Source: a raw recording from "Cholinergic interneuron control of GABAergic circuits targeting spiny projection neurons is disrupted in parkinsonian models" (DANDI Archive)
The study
The authors ask how striatal cholinergic interneurons, which release acetylcholine, act on the GABAergic interneurons that regulate spiny projection neurons, and compare healthy mice with mouse models of Parkinson's disease.

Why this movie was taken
It is one of many repeated trials, collected to compare evoked acetylcholine release in control and model mice. It shows striatum in a live 280 µm sagittal brain slice from a male C57BL/6 Parkinson's-model mouse (keyword: dopamine depletion; the exact model is not given): mouse 2, slice 2, field 2, trial 1. The session label reads "none", probably no drug, but the treatment table is not shown. Two-photon imaging (920 nm) of GRAB-ACh3.0, a membrane sensor that brightens when it binds extracellular acetylcholine. Left: fluorescence, fixed contrast. Right: dF/F against the 3 s before the pulse, black -20% to white +150%. The field is a disc 50 µm across; corners and central dot are unscanned. 190 frames over 9.71 s, about 19.5 per second. One electrical pulse is logged at 4.95 s, from a bipolar electrode outside the field. Frames are smoothed over time (1-2-1) and space; fine flicker is photon noise. Motion and bleaching are uncorrected; orientation may be altered.

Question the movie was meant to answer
Does extracellular acetylcholine signal change around a single electrical pulse in this field, and if so when, where and by how much?

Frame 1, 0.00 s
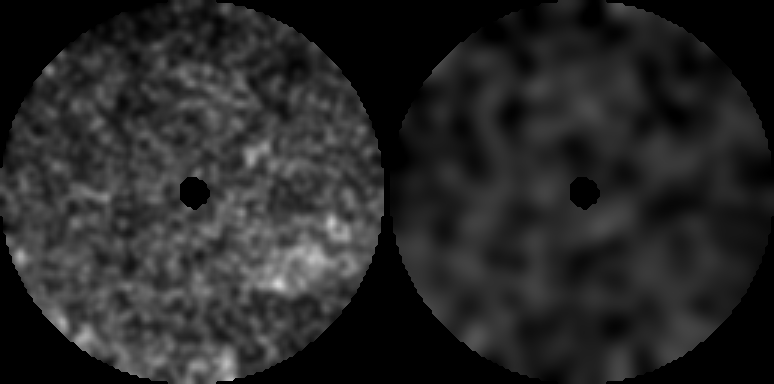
This patch of striatal neuropil is at rest, about 5 s before the pulse. Its acetylcholine comes mainly from cholinergic interneurons, known from other work to be only 1-2% of striatal neurons, but with axons so dense that a 50 µm field should contain many release sites, even with no cell body in view. Many of these interneurons keep firing spontaneously in slices, acetylcholinesterase breaks down the transmitter within milliseconds, and muscarinic autoreceptors restrain further release. Dopamine normally slows these cells through D2 receptors, so dopamine depletion could alter both tone and evoked release.

GRAB-ACh3.0, built on a muscarinic receptor, sits in the membranes of expressing cells and reports acetylcholine reaching them, not the releasing axons themselves. The fine, uneven fluorescence fits sensor spread over tangled dendrites, axons and perhaps glia; a brighter patch near one edge probably holds more sensor-bearing membrane, although resting brightness cannot separate expression from tonic acetylcholine. The dF/F map hovers near zero, with weak mottling that is mostly photon noise, so no local release event stands out. The pulse will ask how much acetylcholine these axons release together, and how quickly it is cleared.

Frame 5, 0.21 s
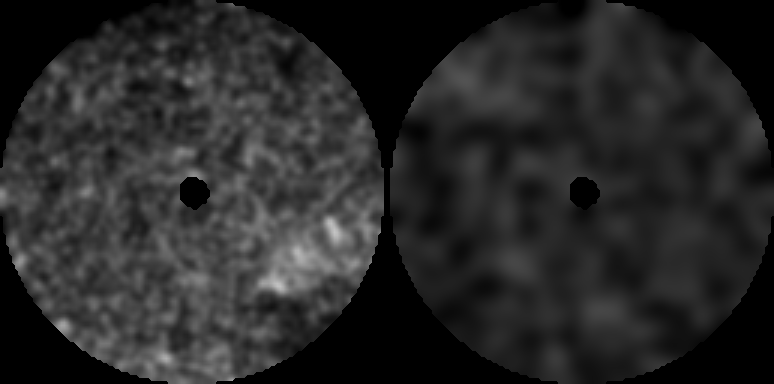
The neuropil stays at rest over these 0.2 s, with no acetylcholine release event that stands out clearly from noise. The dF/F mottling rearranges from frame to frame a few percent above zero, and a brief dark spot beside the unscanned centre comes and goes, most likely noise or a scan effect rather than a local fall in transmitter. One dim stretch of neuropil near the edge rises to about 20% by 0.21 s. Local release could do this, but in weakly fluorescent tissue such a rise is also within reach of photon noise. The sensor-rich patch keeps its place and brightness, and shows no matching rise in dF/F, which fits a stable difference in membrane or sensor content better than a passing burst of release.

This quiet does not mean the cholinergic interneurons are silent. Spontaneous spikes in a few cells could release small amounts that acetylcholinesterase removes before enough sensor is bound, and steady tone would be absorbed into the baseline, because dF/F shows only departures from it. How dopamine depletion has set that tone therefore cannot be read here.

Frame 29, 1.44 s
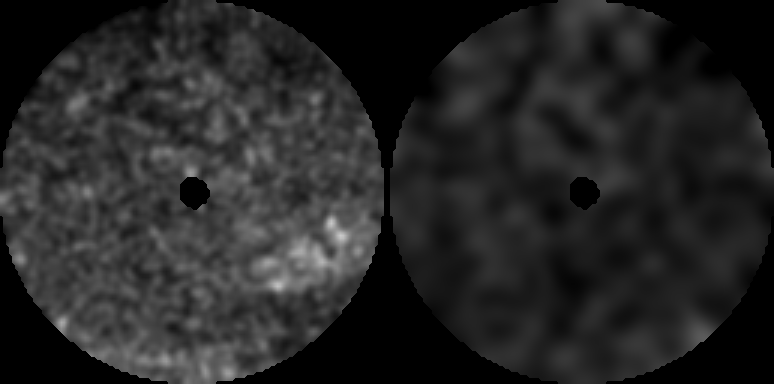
Acetylcholine around these membranes shows no release event above noise over another 1.2 s. Small dF/F blotches, the clearest near one edge at about 1.0 s, are gone 0.2 s later and are matched by dark ones nearby. A real burst of release would probably stay raised over several frames in the same place while the sensor relaxed, so photon noise is the likelier source.

This stretch comes before the 3 s baseline window, and the sensor signal across the field sinks slowly toward that reference, from about 3-4% above it to about 1%. Bleaching of the sensor is the likeliest cause, because such a decline is slow, shared by the whole field and also seen in a control mouse; a slow fall in tonic acetylcholine cannot be excluded. Any spontaneous firing by the cholinergic interneurons is probably too sparse or unsynchronised across their overlapping axons to lift the whole field together.

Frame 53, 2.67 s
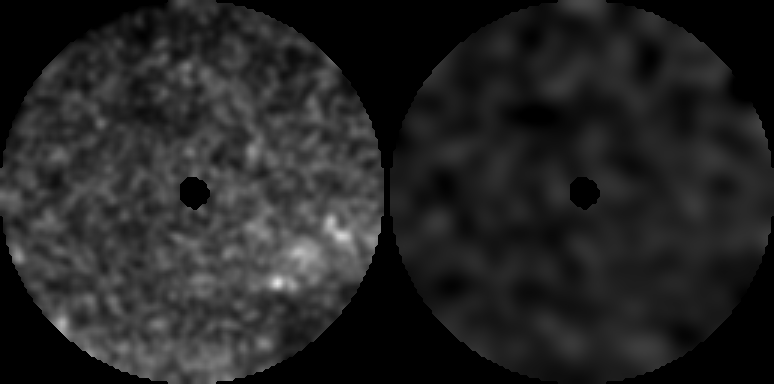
A local group of cholinergic axons probably releases acetylcholine spontaneously at about 2.3 s, long before the pulse. Within two frames, GRAB-ACh3.0 dF/F rises to about 20% over a stretch of neuropil roughly 15 µm across, at the edge of the field and overlapping the outer part of the sensor-rich patch, with its brightest part nearer 40%. It then fades in the same place, to about 12% at 2.47 s and 5% at 2.52 s. The fast rise, slower decay and fixed position fit release reported by this sensor better than photon noise. The inner part of the patch hardly brightens and the tissue shifts by no more than about 0.3 µm, so neither a flicker of the laser nor movement explains it easily.

One or a few interneurons firing, or several nearby varicosities releasing together, could produce such a spot; a single example cannot say which. The rest of the field rises by only 2-3%, so this was not a burst shared by all the axons. Elsewhere the mottling behaves like noise: a dark streak near the unscanned centre at 1.64 s gives way to a faint bright one 0.2 s later, too fast a reversal for clearance and fresh release. From about 1.95 s the tissue is inside the baseline window, so an average near zero is partly built into the calculation.

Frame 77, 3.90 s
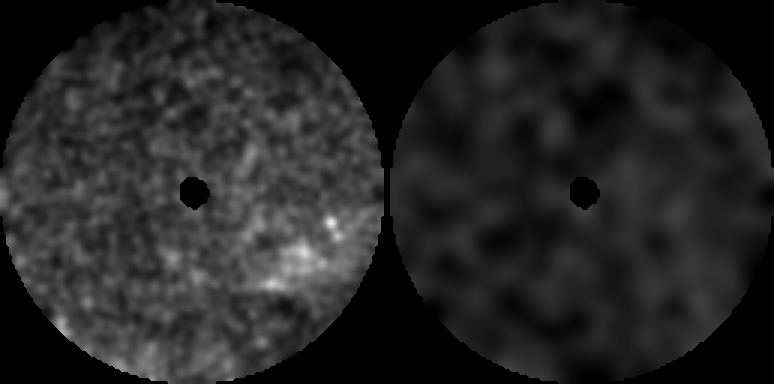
Acetylcholine in this neuropil is back at rest after the local rise at 2.3 s, and shows no further visible change, with about 1 s left before the pulse. The strongest candidate for new local release, a small dF/F spot in the neuropil at 3.49 s, is no longer distinct 0.2 s later, and the spots at 3.29 and 3.90 s lie elsewhere. These spots are smaller than the earlier rise and do not fade in place over several frames, so they again look like noise. The earlier site does not light up again either, so its axons were not releasing at that strength repeatedly.

The sensor-rich patch and the bright point beside it stay in place, so the tissue has not visibly drifted, and a later rise would be hard to blame on slow movement. If the cholinergic interneurons are firing here, their release is probably too small or too scattered in time to stand out. The pulse should test something different: many axons made to release almost at once, perhaps faster than acetylcholinesterase can clear the transmitter.

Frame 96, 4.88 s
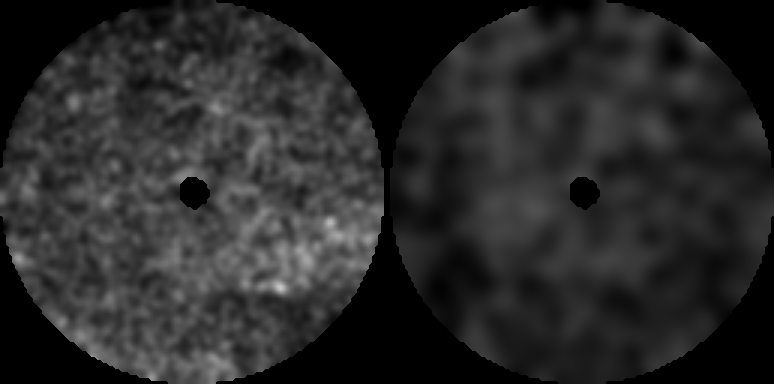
Acetylcholine stays near its resting level until about 4.73 s, while the small dF/F blotches move from place to place without persisting. By 4.88 s the signal is faintly raised across much of the neuropil, with patches up to very roughly 15-20% around and to one side of the unscanned centre. This is broader than the earlier mottling, so it may be the first trace of shared release from many cholinergic axons.

The label precedes the logged pulse by 0.07 s, but axons need not have fired early: the time smoothing borrows from the next frame, whose scan may include the pulse. A spontaneous synchronous release or a noisy frame is also possible. The sensor-rich patch does not stand out in dF/F, so this hint does not simply follow resting brightness. If it is evoked, dF/F should climb steeply in the next few frames; noise should vanish.

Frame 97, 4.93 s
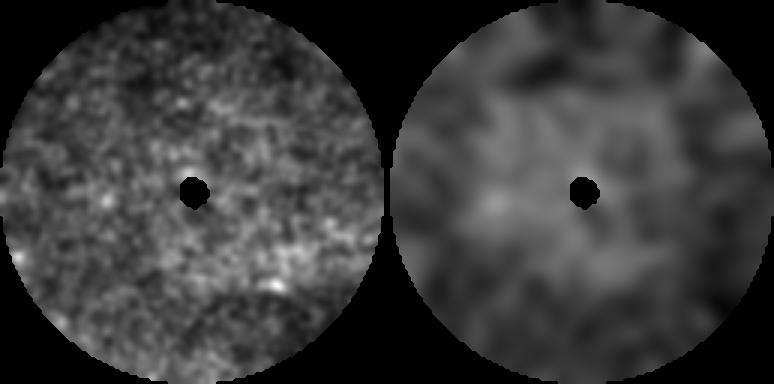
The cholinergic axons are now very probably releasing acetylcholine together. Within one 0.05 s step, GRAB-ACh3.0 dF/F climbs from roughly 10-20% to about 40-60% across the central neuropil, and a small spot to one side reaches perhaps 70-80%. This weakens the noise explanation for the previous frame. The likely mechanism is that the pulse fires many axons directly, calcium enters their varicosities and vesicles fuse almost at once, releasing transmitter faster than acetylcholinesterase removes it; excited glutamatergic inputs could also contribute.

The frame is labelled 0.02 s before the logged pulse, but its scan probably spans the pulse and smoothing adds some of the next frame, so exact onset cannot be read. Much of the periphery lags at about 10-30%. If the ring-shaped field is scanned in a spiral, outer membranes may simply have been sampled earlier, so this need not mean release spreads from the centre. The sensor-rich patch still does not lead the rise.

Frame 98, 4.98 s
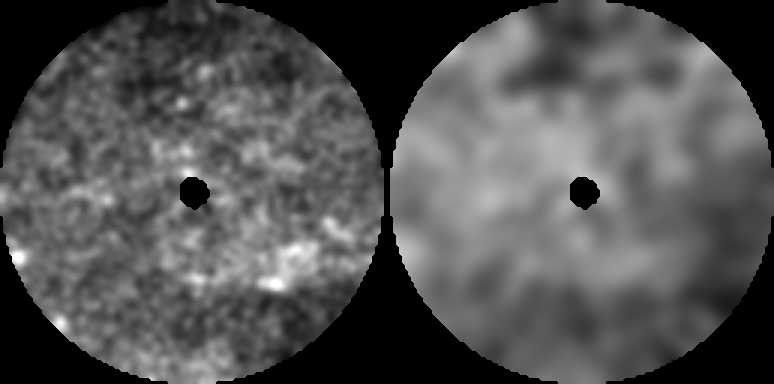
Acetylcholine is still building up around these membranes, and the response now involves most of the field. In one 0.05 s step, GRAB-ACh3.0 dF/F rises from about 30-60% to roughly 50-90% across the central neuropil. The small spot that led earlier stays in place at about 100%, so it may mark membrane close to active release sites, though smoothing shares data between these frames. Since vesicle release after one pulse probably lasts only milliseconds, much of this climb may be sensor binding and temporal smoothing rather than continuing release.

On one side the lagging periphery has caught up, to about 70% with edge patches near 100%, while the opposite side has mostly reached only about 40%. The centre leads by the same step in other fields of this study, including one from a control mouse, so scan order explains that lead better than outward spread; the difference between the two sides is more likely to reflect local release or sensor. Pockets near two edges remain at about 0-30%. They lie in dimmer neuropil and may be cell bodies or fibre bundles with little sensor or few cholinergic varicosities. The sensor-rich patch visibly brightens, but its fractional rise, about 36%, is smaller than that of the field as a whole.

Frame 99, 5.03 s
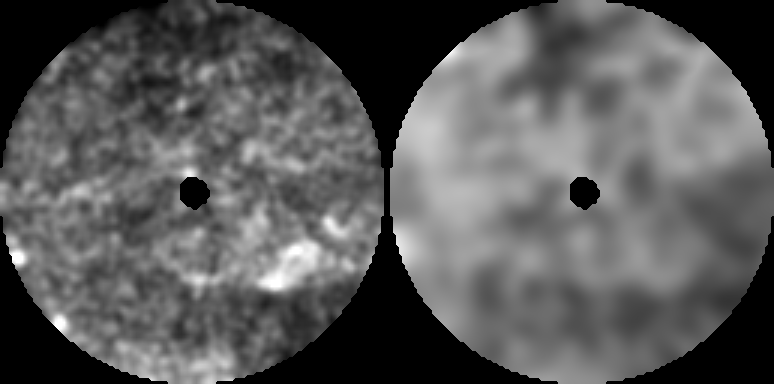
The evoked acetylcholine signal is levelling off, about 0.1 s after its steep rise began. GRAB-ACh3.0 dF/F in the central neuropil has stopped climbing and stays at roughly 50-90%, while the periphery still gains, one side of it to about 70-100% with its brightest patches near 120%. Averaged over the field, the rise now stands at about 64%. Vesicle release from the cholinergic axons has probably ended, and acetylcholinesterase may already have removed much of the free transmitter. A plateau here would mean that binding and unbinding of the slower sensor are near balance, so it should not be read as sustained release.

The later gain at the edge again fits scan order, though more local release there is possible. The small leading spot has merged into a broader bright area, which weakens the earlier suggestion that it marked a discrete release site. The two weak pockets have risen only to about 15-35%, so their membranes do receive some acetylcholine, but less than most of the field, as expected where sensor or cholinergic varicosities are sparse.

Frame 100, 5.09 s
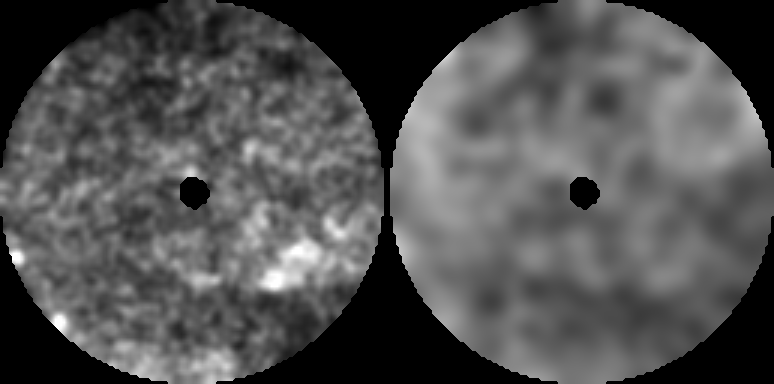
Acetylcholine clearance now appears to be outpacing release, because the sensor signal has started to fall about 0.14 s after the pulse. GRAB-ACh3.0 dF/F drops from roughly 50-90% to 40-70% over much of the central neuropil, and from about 70-100% to 55-90% along the side that peaked late. The drop is shared by a broad region, so photon noise alone is unlikely, and the sensor-rich patch keeps its place, which argues against tissue movement.

The plateau was therefore brief, which supports a short burst of release followed by acetylcholinesterase hydrolysis and diffusion. Free transmitter has probably fallen further than dF/F shows, since bound sensor must still let go of it. The decline is uneven: a stretch of neuropil near the opposite edge slips only from about 65-90% to 55-80%, and a small patch on the late-peaking side stays near 100%, perhaps through later sampling, more local release or noise. This early fall cannot yet show whether dopamine depletion has altered clearance.

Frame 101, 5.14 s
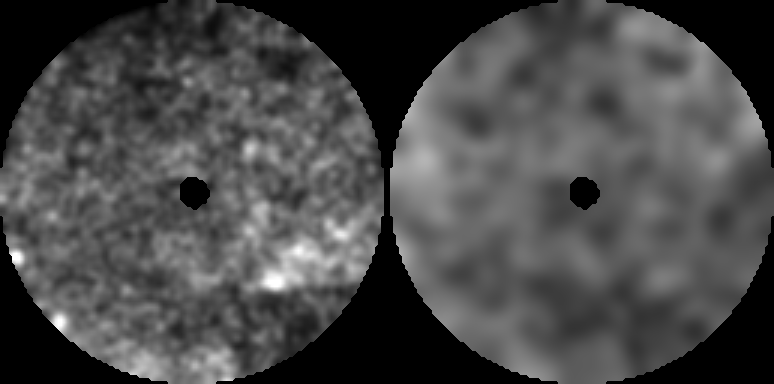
The acetylcholine response keeps decaying, so clearance still outpaces any remaining release. GRAB-ACh3.0 dF/F slips from roughly 40-70% to 30-55% across much of the central neuropil. The opposite edge now falls too, mostly to 45-70%, so its delay fits later sampling or noise better than prolonged release there. On the side that peaked late, most membranes drop to about 55%, but one small patch still stands near 95%, where it has stayed since the peak; transmitter may linger or have been released more heavily there.

With the axons' burst probably over, acetylcholinesterase has likely removed part of the evoked transmitter, and the fall reflects both this clearance and acetylcholine unbinding from the sensor, in proportions this signal cannot separate. The signal remains well above rest, but this does not require free acetylcholine to be equally high. Two small pockets of neuropil stay low, at about 15-30%, in the same places in both frames; they may be cell bodies or fibre bundles, but temporal smoothing makes such persistence weak evidence. The sensor-rich patch stays put, so drift does not explain the decline.

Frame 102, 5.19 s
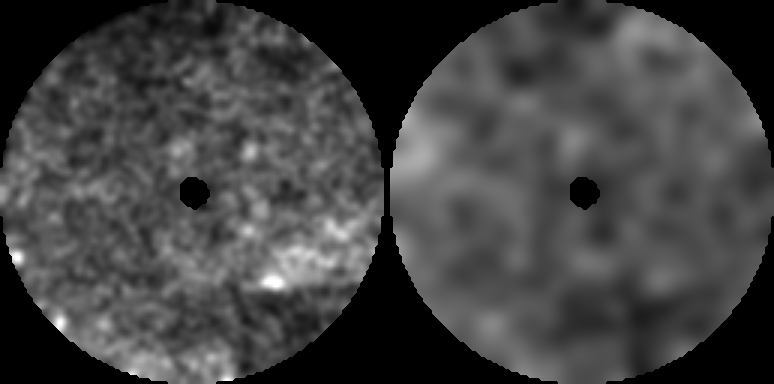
The acetylcholine signal keeps decaying, but in smaller steps, as expected if little new release follows the burst and acetylcholine is leaving the sensor roughly exponentially. GRAB-ACh3.0 dF/F falls from about 40-55% to 30-45% over much of the central neuropil, roughly half its peak level about 0.25 s after the pulse. Because the sensor itself relaxes slowly, this time course sets an upper limit on how long free transmitter lasted, rather than measuring acetylcholinesterase speed.

One edge patch still holds near 75-90%, so more local release or slower removal remains possible there, although edge noise is not excluded. A small spot beside the unscanned centre rises to about 60%, but without repetition it is better read as noise than fresh release. Among the low pockets, one near the centre now nearly matches its surroundings while others persist, which weakens the cell-body or fibre-bundle explanation for that one.

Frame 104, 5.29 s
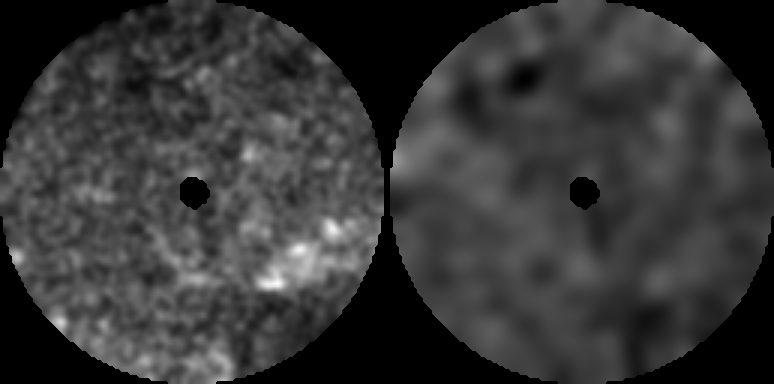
Acetylcholine is still leaving the sensor across the whole field, with no sign of a second release. About 0.34 s after the pulse, GRAB-ACh3.0 dF/F has fallen through two small steps from roughly 30-45% to 20-30% over much of the central neuropil, about a third of its peak. The slowing fall fits the tail of a single release burst. Sensor unbinding must shape it, but is unlikely to be the whole story: in other work, inhibiting acetylcholinesterase prolonged the same sensor's response to one pulse in striatal slices [PMC13449880], and the signal halves faster than this in some other fields of this study, so the sensor can relax more quickly than it does here.

The bright edge patch loses its lead, dropping from about 75-90% to mostly 40-55%, with only a thin rim higher. That argues against continuing release there, though a larger initial local dose remains possible. The spot beside the unscanned centre fades, supporting noise.

One dim pocket dips to zero or slightly below. A pause in cholinergic firing could lower tonic acetylcholine, but should affect more of this shared axonal field, so noise over weak resting fluorescence is likelier.

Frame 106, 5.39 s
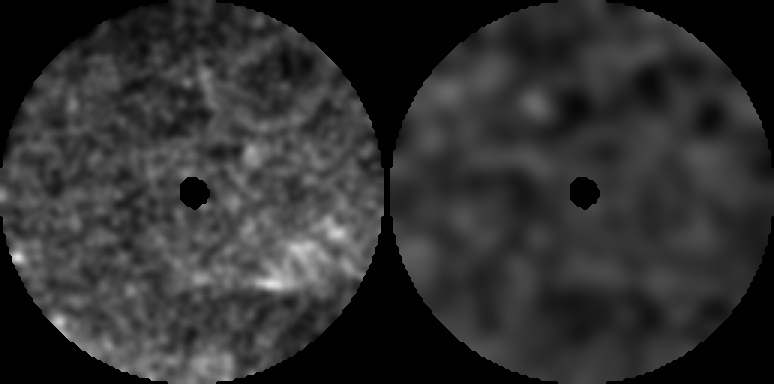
The acetylcholine response is fading toward rest, about 0.44 s after the pulse, and the cholinergic axons show no second wave of release. GRAB-ACh3.0 dF/F slips from roughly 20-30% to 10-20% over much of the neuropil, while the edge that held high longest falls to about 15-30% and no longer stands out much. Slower clearance at that edge is therefore hard to argue for. What remains probably combines the last clearance of transmitter with the sensor's own relaxation.

The dip to zero in one dim pocket fades as other dips appear elsewhere, mostly in weakly fluorescent neuropil, which supports noise over a local loss of tonic acetylcholine. A small spot beside these dips reaches about 40% over two frames; smoothing links those frames, so fresh release is possible but unproven. A field-wide undershoot, as a synchronised pause in cholinergic firing might produce, is not visible, although residual sensor signal could hide one.

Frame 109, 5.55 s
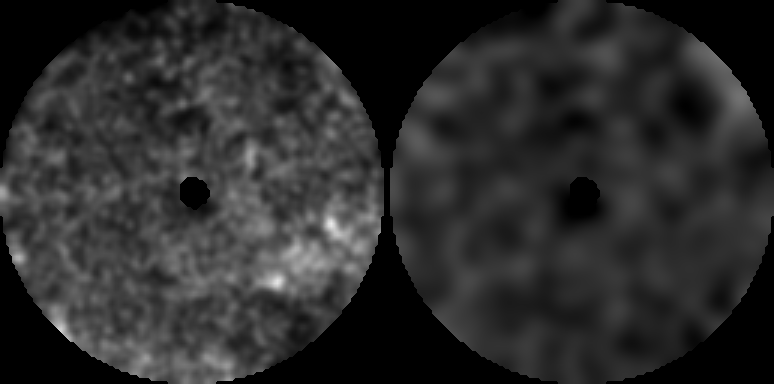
The acetylcholine response is close to rest about 0.6 s after the pulse, with the last of the sensor probably releasing its bound transmitter. GRAB-ACh3.0 dF/F slips from roughly 10-20% to 5-15% over much of the neuropil, a step now barely larger than the noise. The small spot that reached about 40% fades within one frame, which argues against fresh release there.

A strip of edge neuropil rises to about 40-50% over the last two frames while a dim pocket beside it falls below baseline. Local release could raise the strip but would not lower its neighbour, so edge noise or a slight tissue shift is likelier, although the sensor-rich patch has not clearly moved. The deep dip beside the unscanned centre recalls the baseline artefacts there. With no shared fall below baseline, these dips do not show a pause in cholinergic firing.

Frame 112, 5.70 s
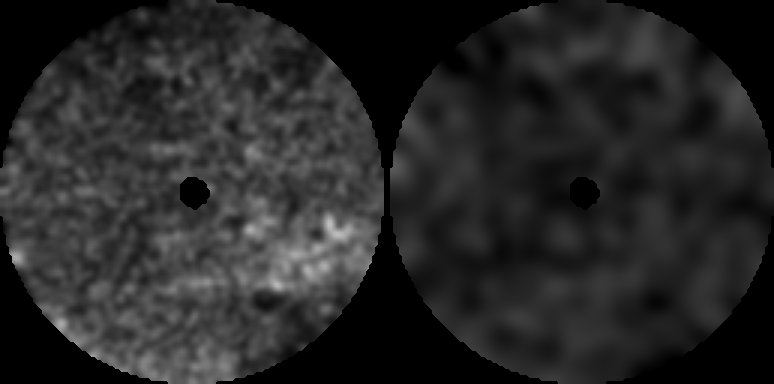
Acetylcholine is now nearly back to its pre-pulse level at these membranes, about 0.75 s after the pulse. GRAB-ACh3.0 dF/F eases from roughly 5-15% to 0-10% over much of the neuropil, so most sensor has probably released its transmitter. A small tail of tonic or evoked acetylcholine could still hide in the mottling.

The raised edge strip fades to about 15-25% while the neighbouring dip becomes shallower, which favours noise or a brief shift over local release. The dip beside the unscanned centre widens, then vanishes within one frame, too quickly for a real fall and recovery of acetylcholine reported by this slow sensor. A new small dip beside the sensor-rich patch matches a dark spot in fluorescence, but with no shared undershoot it is not evidence of a cholinergic pause. Such a pause, known from other work to follow synchronous excitation, could still lower tone by less than this single trial can resolve.

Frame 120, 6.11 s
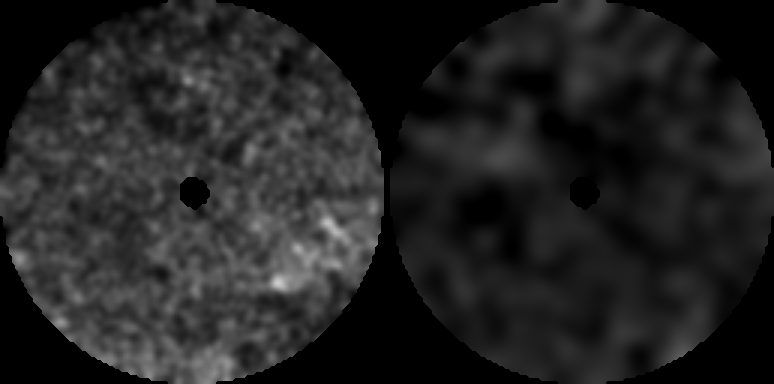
Acetylcholine has settled around its pre-pulse level, about 1.15 s after the pulse, and the cholinergic axons show no later wave of release. GRAB-ACh3.0 dF/F averaged over the field eases from about 3% to zero by 5.9 s and about -2% at the end, so most of the sensor has probably unbound its transmitter. The dip beside the sensor-rich patch is gone by 5.86 s, as expected of noise, and the patch itself keeps its place.

The slight fall below zero is no deeper than the slow decline already under way before the pulse would predict, so bleaching explains it without a pause in cholinergic firing, although a pause lowering tone by a percent or two would be lost in it. In the last two frames, several dips to about -15 or -20% cluster in one part of the field, while neuropil between them rises to roughly 20%. A pause should lower these overlapping axonal territories together rather than leave adjacent patches moving in opposite directions, so noise shared between smoothed frames is likelier. A dip that persists and spreads would be stronger evidence.

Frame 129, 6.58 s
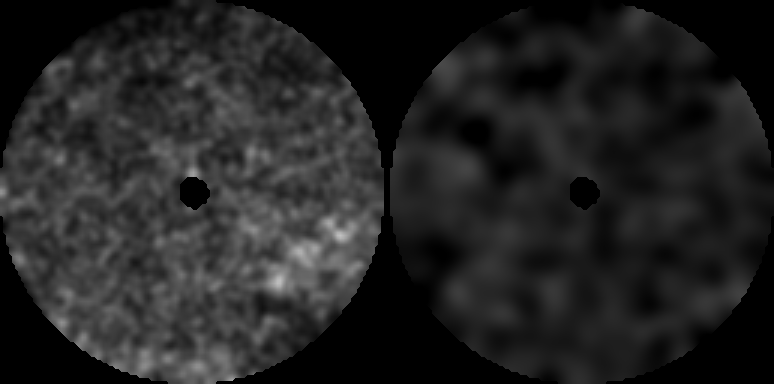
Acetylcholine stays around its pre-pulse level from about 1.15 to 1.6 s after the pulse, with no second wave of release and no visible pause in the cholinergic interneurons. The clustered dips that could have hinted at a pause have largely broken up by 6.27 s, and GRAB-ACh3.0 dF/F averaged over the field stays between about -2% and zero. The dips neither persisted nor spread, which supports noise.

A dip does recur between 6.42 and 6.58 s, close to one of the earlier dips, but it lies in weakly fluorescent neuropil, where a few lost photons produce a large fractional change. The raised patches also shift from place to place instead of fading where they arose, unlike local release reported by a slow sensor. The sensor-rich patch keeps its place and roughly its brightness, so neither drift nor strong bleaching is obvious. A shallow fall in tonic acetylcholine could still go unseen in this single trial.

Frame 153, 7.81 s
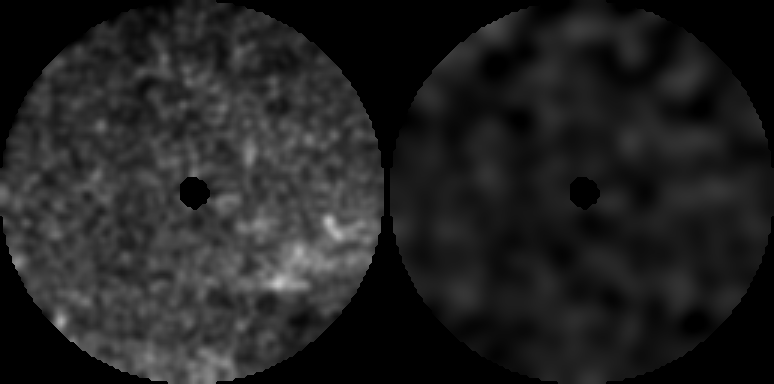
Acetylcholine stays at about its pre-pulse level from 1.6 to 2.9 s after the pulse, so the evoked release has ended without a visible second wave or rebound. GRAB-ACh3.0 dF/F averaged over the field sinks slightly, from about -1% to -3%. Sensor unbinding after the pulse could not carry it below baseline; mild bleaching is the likeliest cause, because the signal was already sinking slowly before the pulse and does so in a control mouse too. It is too small and gradual to read as a fall in tone.

The recurring dip in weakly fluorescent neuropil is weaker at 6.78 s, dips appear nearby at 7.19 and 7.60 s, and they fade in between. Such local, intermittent dips do not resemble a pause shared by overlapping cholinergic axons. In other slices, pauses after a thalamic volley lasted about 0.6-1.1 s [PMC12187130], so one following this pulse would probably be over by now, unseen. The sensor-rich patch holds its place, so the return to baseline is unlikely to reflect tissue drift.

